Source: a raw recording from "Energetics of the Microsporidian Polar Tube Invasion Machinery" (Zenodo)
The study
The authors film live spores of the microsporidian Anncaliia algerae in a polar tube firing (germination) assay, in media containing 0, 0.5, 1, 2, 3 or 4% methylcellulose, a thickener that raises the viscosity of the surroundings; 0% is the control.

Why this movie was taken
It is one recording of many, spore 5 of the 2% condition; the collection allows spores to be compared across methylcellulose concentrations. One greyscale channel of high-speed transmitted light (exact contrast method uncertain); brightness reflects refraction and focus, not a label. Field 64.0 by 19.1 µm, 0.0762 µm per displayed pixel. 201 frames, 7.59 ms apart (about 132 per second), 0 to 1.52 s. Time 0 is only the start of the clip; the germination trigger, its timing and the temperature are not known. The authors cropped the clip in space and time around one spore, but other spores and their tubes may be in view, and the record does not say which spore is the intended one. All frames are kept, with light smoothing, 2x enlargement and a fixed nonlinear contrast curve that boosts faint detail near background grey.

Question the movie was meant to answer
How does a spore behave in this assay in 2% methylcellulose, and if anything changes, when, where and how fast?

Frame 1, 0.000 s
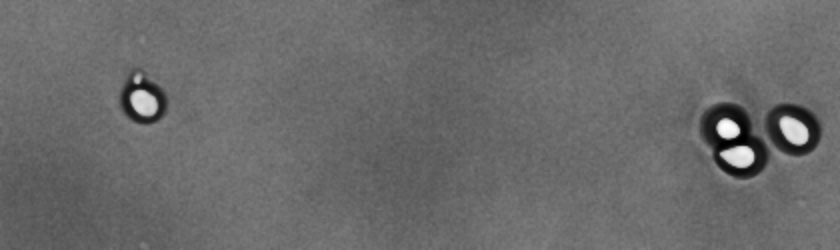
These are spores of *Anncaliia algerae*, an intracellular parasite whose walled spore carries a polar tube coiled around its contents. In other work, germination builds pressure inside the spore, probably through water entry and swelling of the polaroplast and posterior vacuole. The anterior wall then gives way, and the tube shoots out within about a second or two, turning inside out as it extends to roughly 100 µm. The sporoplasm, including the nuclei, is squeezed through this narrow conduit, normally into a host cell. Here there is no visible host, and 2% methylcellulose thickens the surroundings, so the experiment probes how the machinery copes with extra external drag.

Four spores are in view: one alone, and a touching pair with a third neighbour. All four still look full, because their dense contents refract light into a bright core inside a dark rim, as expected before the cargo leaves. No long tube is visible. The solitary spore differs in having a tiny refractile bump at one end. This could be the first stretch of polar tube breaking through the apex, or just a particle stuck to the wall; only growth in later frames would tell. The three grouped spores show no protrusion and appear to be dormant or still primed.

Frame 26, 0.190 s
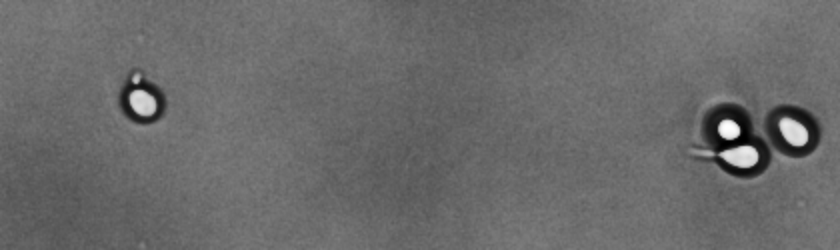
The lower spore of the touching pair has germinated. Its wall gave way between 0.129 and 0.160 s, and the polar tube is now firing from the apex toward which its tapered contents already pointed. The tube extends from about 1 µm at 0.160 s to a little over 2 µm at 0.190 s, roughly 40 µm/s, as a straight thread. It is probably everting at its tip under internal pressure.

As the tube advances, the spore body shifts a few tenths of a micrometre the opposite way, as expected if drag on the tube pushes back on a spore not firmly anchored. Its core remains bright and full, so most of the sporoplasm is probably still inside.

This spore was therefore primed, not dormant. Its two neighbours remain closed, so contact has not triggered them so far. The solitary spore's bump has not grown, which argues against active firing and favours a stuck particle or stalled tube.

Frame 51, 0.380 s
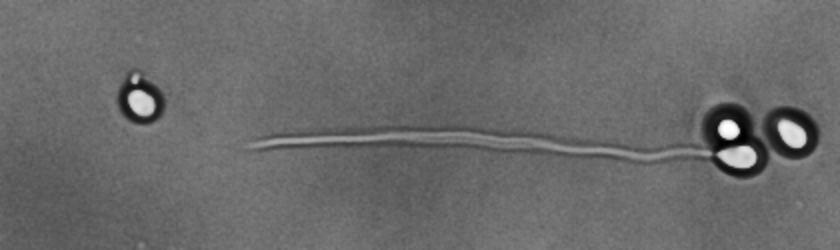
The polar tube has accelerated to its full firing speed. It lengthens from about 2 µm to 6-7 µm by 0.251 s, 18 µm by 0.319 s and about 36 µm by 0.380 s. Its tip speed climbs from roughly 60 to about 290 µm/s by 0.350 s and then holds near 300 µm/s, the top speed reported for this species in other work [PMC10468886]. The tube has therefore not slowed so far in 2% methylcellulose.

The bends laid down near the spore stay in place while new tube appears beyond them. This supports eversion at the tip, with tube travelling forward inside the part already everted; pushing out a finished rod would carry the bends along. It also means the finished outer wall does not have to slide through the thick medium, which would keep external drag small as the tube lengthens.

The spore recoils no further despite the faster firing, which weakens my drag-recoil reading; a small late shift is shared by all the spores and is probably drift. Its core stays large and becomes faintly mottled by 0.350-0.380 s, so its contents are beginning to rearrange. In other work sporoplasm starts to enter the tube once it is about half extended [PMC10381864], so some cargo may already be moving, though nothing here shows it directly. The other three spores are unchanged.

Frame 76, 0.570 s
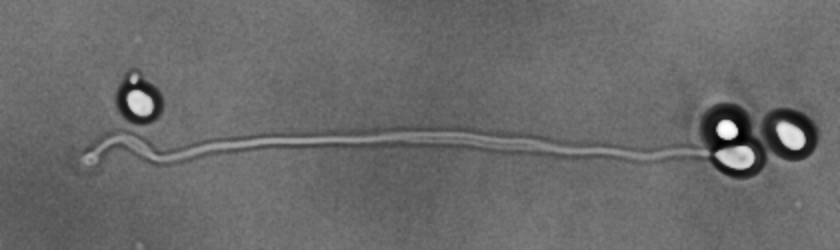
The polar tube leaves its fast phase abruptly and its far end starts to bend over. The tip still runs at about 300 µm/s up to 0.403 s, when the tube is about 43 µm long, then drops within a frame or two to roughly 85 µm/s. From 0.441 to 0.509 s a faint, looped distal stretch lies ahead of the sharp tube, probably newly everted tube out of focus, so the true tip is uncertain. By 0.570 s the sharp tube is about 50 µm along its curve.

The older tube keeps its shape, as tip eversion predicts, but the last few micrometres swing into an arch. The slowing could reflect falling pressure, drag or the last of the tube running out. The curling need not mean an obstacle or the thick medium: a tube in a control without methylcellulose also curls up at its far end, and everted tubes of this species are known to end in a J-shaped hook [PMC10468886].

The small refractile knob at the end could be tube curling or seen end-on, or the first cargo. The spore's core keeps its extent but dims in patches, with the darkest toward its posterior, while the neighbours' cores do not change. Its contents are therefore being redistributed, and cargo may be entering the tube. The other spores remain closed.

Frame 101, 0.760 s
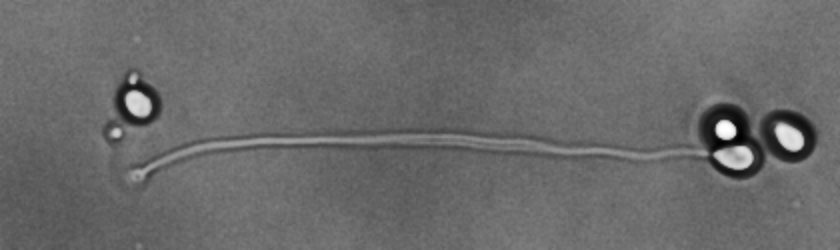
The polar tube's far end is curling out of the focal plane, so the visible tube shortens without clear retraction. By 0.600 s the arch has grown toward the solitary spore, and the two appear to meet without moving that spore. By 0.631 s the middle of the arch is only a faint blur, splitting the sharp tube into a proximal length and a detached-looking hook. The hook shrinks from about 4 µm to a bright dot about 1 µm wide by 0.760 s, while the proximal end swings 1-2 µm sideways.

A still-joined tube coiling in depth would explain this best; a break cannot be excluded. If tube is still being added it should appear at the tip, so the swing of tube already laid down is better read as the distal end curling, as it also does without methylcellulose. The earlier knob vanished and a similar one marks the new exit point, so it was probably obliquely viewed tube, not cargo. The dot could likewise be tube end-on, or emerging sporoplasm.

The older tube holds its course. The fired spore's core keeps its extent, but a dark streak grows through its middle, so its contents continue to be redistributed; how much has entered the tube cannot be read from this. The other spores stay closed.

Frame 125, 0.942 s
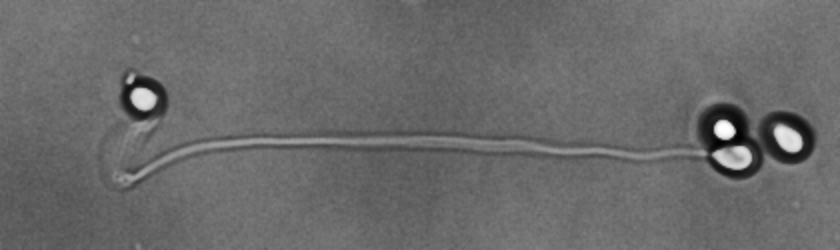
The fired spore's polar tube is still moving at its far end, and the distal loop now seems to push on the solitary spore. The bright dot slips about 1 µm to that spore's underside by 0.790 s, roughly 30 µm/s, then spreads into a streaked band. By 0.942 s, faint arcs run from this band back to the sharp tube's end. The dot was therefore probably tube seen end-on rather than a sporoplasm droplet, and a continuous loop crossing focus is now favoured over a break.

The solitary spore shifts about 0.6 µm and turns by roughly 20°, while the grouped spores barely move, so this is not drift. Its bump turns with it and is evidently attached to the wall. The sharp tube also reaches 1-1.5 µm further, probably because eversion or elastic straightening is loading the loop.

The proximal tube holds its course. The streak inside the fired spore keeps darkening although the core's outline does not shrink. This would fit cargo moving into the tube while fluid takes its place, but nothing has yet come out of the far end. The other spores stay closed.

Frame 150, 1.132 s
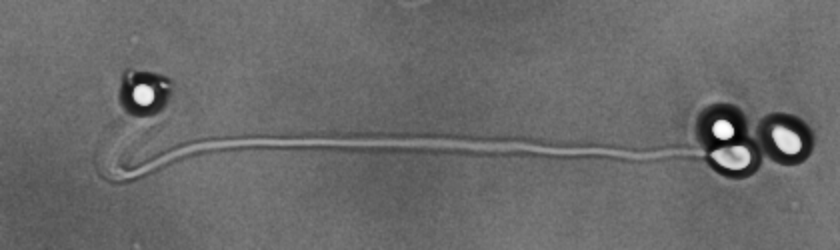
The fired spore's polar tube has probably slid beneath the solitary spore and is now emerging on its far side, while its long proximal part pulls straighter. A refractile spot appears beyond the solitary spore by about 1.003 s, next to the core, and by 1.132 s it is a short streak reaching just past the rim. It advances only about 0.5-0.7 µm, near 5 µm/s, so any eversion still going on is far slower than in the fast phase. The streak could instead be a wall feature rotating into view or the solitary spore starting to fire, though the latter would be unusually slow beside its neighbour's 40 µm/s start.

The bends that the proximal tube had kept since firing lose roughly 40% of their height during this interval, with no droplet yet in sight. The tube is therefore being stiffened from inside or pulled taut, perhaps as dense contents fill and pressurise it, or because its far end is caught under the spore.

The solitary spore is also being tipped: its core shrinks from about 2.1 to 1.7 µm across and becomes round, probably approaching an end-on view, while its bump narrows and fades. This fits the tube wedging under it.

The loop's return limb now looks more continuous, further supporting an unbroken tube. The streak inside the fired spore darkens further, and the grouped neighbours stay closed.

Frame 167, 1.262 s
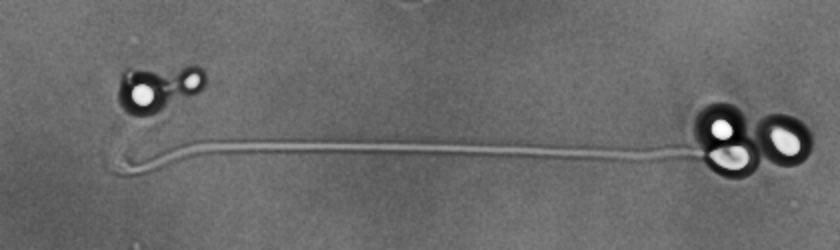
A droplet of sporoplasm, the infectious cargo, is probably now leaving the polar tube's far end, beyond the solitary spore. The streak creeps outward at about 5 µm/s, then at nearly 20 µm/s up to 1.231 s. A bead then appears at its tip within a single frame interval, by 1.239 s, about 1 µm beyond where the streak ended. The bead barely advances but swells from about 1.7 to 2.2 µm across its dark rim by 1.262 s, as expected when fluid cargo rounds up outside a narrow conduit. Such a sudden start suggests that the tip has just opened.

The long tube supplies the likeliest source: as the droplet swells, the tube goes on straightening and its distal loop shifts by 0.5-1 µm, perhaps as flowing contents stiffen it or as it begins to shorten. In another spore in 2% methylcellulose, with no second spore in the way, a similar bead bursts from the curled end of the fired tube itself. The solitary spore's core stays unchanged, which argues against its own discharge, although the junction is hidden.

The fired spore's core keeps its extent and its dark streak, as expected if only part of the cargo has left so far. The other two grouped spores remain closed.

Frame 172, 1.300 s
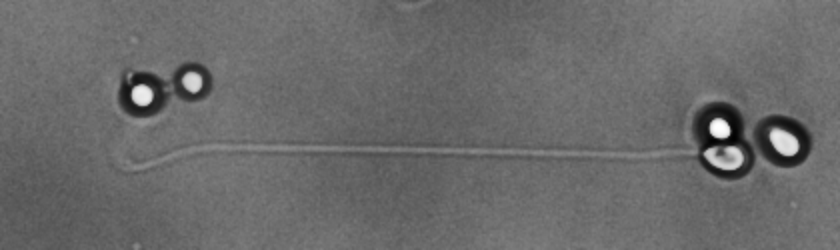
The spore is now delivering its cargo quickly: the sporoplasm droplet beyond the solitary spore swells steadily from about 2.2 to 3.0 µm across its dark rim in 38 ms and becomes rounder. If the rim tracks its true edge, its volume has more than doubled, so flow continues although tip advance has stopped.

Meanwhile the whole polar tube loses refractile contrast, most of it between 1.277 and 1.300 s, while the spores stay similarly sharp. Dense sporoplasm has probably been passing through it and is giving way to more dilute fluid, though narrowing or a slight change in tube height could contribute. This coincidence strengthens the long tube as the droplet's source.

The fired spore moves about 0.5 µm toward its tube, more than its neighbours, probably because the tube is shortening as cargo leaves and pressure falls. A dark patch sharpens in its anterior half, yet its outline does not shrink. Incoming water or an expanding posterior vacuole may be replacing the departing cargo; in other work that vacuole enlarges markedly as the sporoplasm is released [PMC10381864]. The other grouped spores stay closed.

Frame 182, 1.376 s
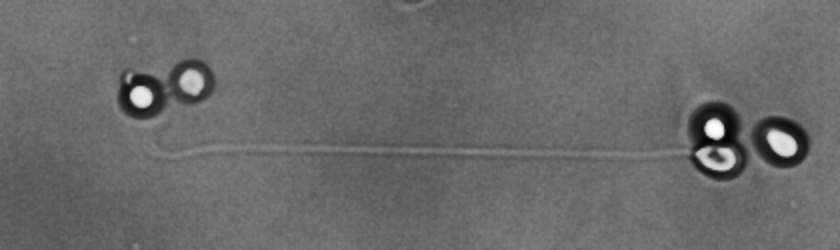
The spore is still delivering sporoplasm, but the flow is fading, while its polar tube pulls straight and probably shortens. The droplet grows from about 3.0 to 3.5 µm in 76 ms. In volume that is roughly as much as in the previous 38 ms, and about half of it comes in the first 22 ms, so the rate falls quickly after about 1.32 s. Its core dims and broadens, perhaps because the cargo is taking up water or diluting, though a slight focus change could add to this.

The distal loop draws back toward the fired spore by roughly 2-3 µm, mostly between 1.322 and 1.345 s, and its bend flattens. The fired spore meanwhile creeps about 0.5 µm toward the tube, more than its neighbours. Tension from a shortening tube fits both; in other work tubes of this species shorten rapidly once the sporoplasm is released [PMC10468886]. Some of the loop could also have left focus.

Inside the fired spore, dark patches merge into one irregular void ringed by bright material, without obvious shrinkage of the wall. Dilute fluid is probably replacing dense contents, perhaps by vacuole expansion. The other grouped spores stay closed.

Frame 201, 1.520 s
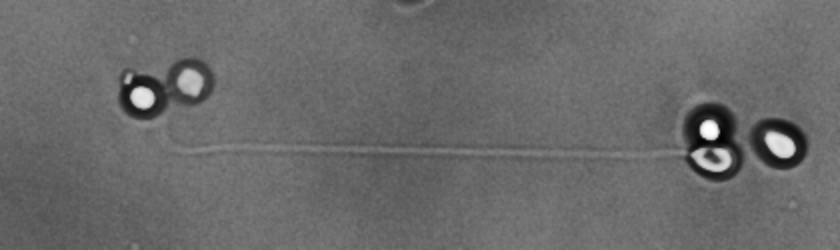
Sporoplasm delivery has nearly stopped, while the polar tube keeps pulling in slowly. The droplet gains only about 0.1-0.2 µm over 144 ms, barely above measurement error, so the driving pressure is probably almost spent. Its core keeps dimming, which fits water uptake or a small focus change.

The distal bend draws back another 1 µm or so toward the fired spore, and its faint return limb swings from beneath the solitary spore toward the gap beside the droplet. This strengthens the tube as the droplet's source, though the junction stays unresolved. The fired spore and its touching neighbour creep together about 0.4 µm toward the tube, roughly twice as far as the third spore, consistent with a tube under tension.

The fired spore keeps its outline and internal void, so its wall has not collapsed. Its two neighbours remain closed. In this 2% methylcellulose recording, one spore thus opened near 0.15 s, fired at up to about 300 µm/s, and probably released cargo about 1.1 s after opening.

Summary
A microsporidian spore works as a pressurised injector: internal pressure everts a coiled polar tube, then drives the sporoplasm through it. Here the lower spore of the touching pair opened near 0.14 s. Its tube accelerated from about 40 to 300 µm/s, held that speed from about 0.35 to 0.40 s, and reached roughly 36 µm by 0.380 s and 50 µm in focus by 0.570 s. Bends that stayed in place while new tube appeared beyond them support eversion at the tip.

At about 0.40 s the tip slowed abruptly to some 85 µm/s. The distal tube then curled, looped out of focus and apparently pushed and tipped the solitary spore. From about 0.95 s the proximal tube straightened. A streak emerged beyond the solitary spore from about 1.0 s, and at 1.239 s a droplet, probably sporoplasm, burst from its end and swelled. As the droplet grew, the tube lost contrast, and a dark void formed inside the fired spore, whose wall kept its outline. Growth had nearly stopped by 1.520 s, while the distal bend kept drawing back. The other grouped spores stayed closed.

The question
The movie answers clearly that a spore can fire fully in 2% methylcellulose, and when: closed at 0.000 s, opening near 0.14 s, fastest at 0.35-0.40 s, long tube by 0.570 s. It answers partly how far and how completely. The distal tube leaves focus, so about 50 µm is a minimum length and late speeds are uncertain.

Cargo release at about 1.24 s is probable (droplet present at 1.300 and 1.520 s). The tube-droplet junction is hidden by the solitary spore, but that spore's core did not change, whereas the fired spore and its tube changed exactly as the droplet swelled. In one other 2% recording a similar droplet came from the curled tip of the fired tube itself, with no other spore there.

One 0% control also fired at about 300 µm/s, curled at its end and kept its cargo waiting, so no slowing by methylcellulose is obvious; single recordings cannot exclude a modest effect.

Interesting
1. Cargo emerged about 0.8 s after the fast phase ended, and the tube faded as the droplet swelled. The wait matches the static phase described in other work, where sporoplasm begins to enter the half-extended tube and later pauses, perhaps because the tip opens late [PMC10381864]. The sudden bead and the earlier straightening and internal streak fit this, but the cause remains speculative. The wait was about 0.7 s in another 2% spore and about 1.2 s in one control. Labelling nuclei and membrane during high-speed, multi-plane imaging would test it.

2. The droplet ended about 3.6 µm across, a volume close to the fired spore's apparent volume, yet that spore did not shrink. Water probably entered the spore, the droplet or both, perhaps through posterior vacuole expansion. Dark rims exaggerate size, so confidence is low to moderate. Vacuole dye, quantitative phase imaging and changed osmolarity would help.

3. The distal bend drew back by several micrometres after 1.3 s, while the fired spore and its touching neighbour crept toward the tube. The tube probably shortens elastically as pressure falls; shortening after release is known in this species [PMC10468886]. Straightening is sure; true shortening here is moderately sure, since tube may leave focus. Tracking marks along a labelled tube in three dimensions would distinguish these.

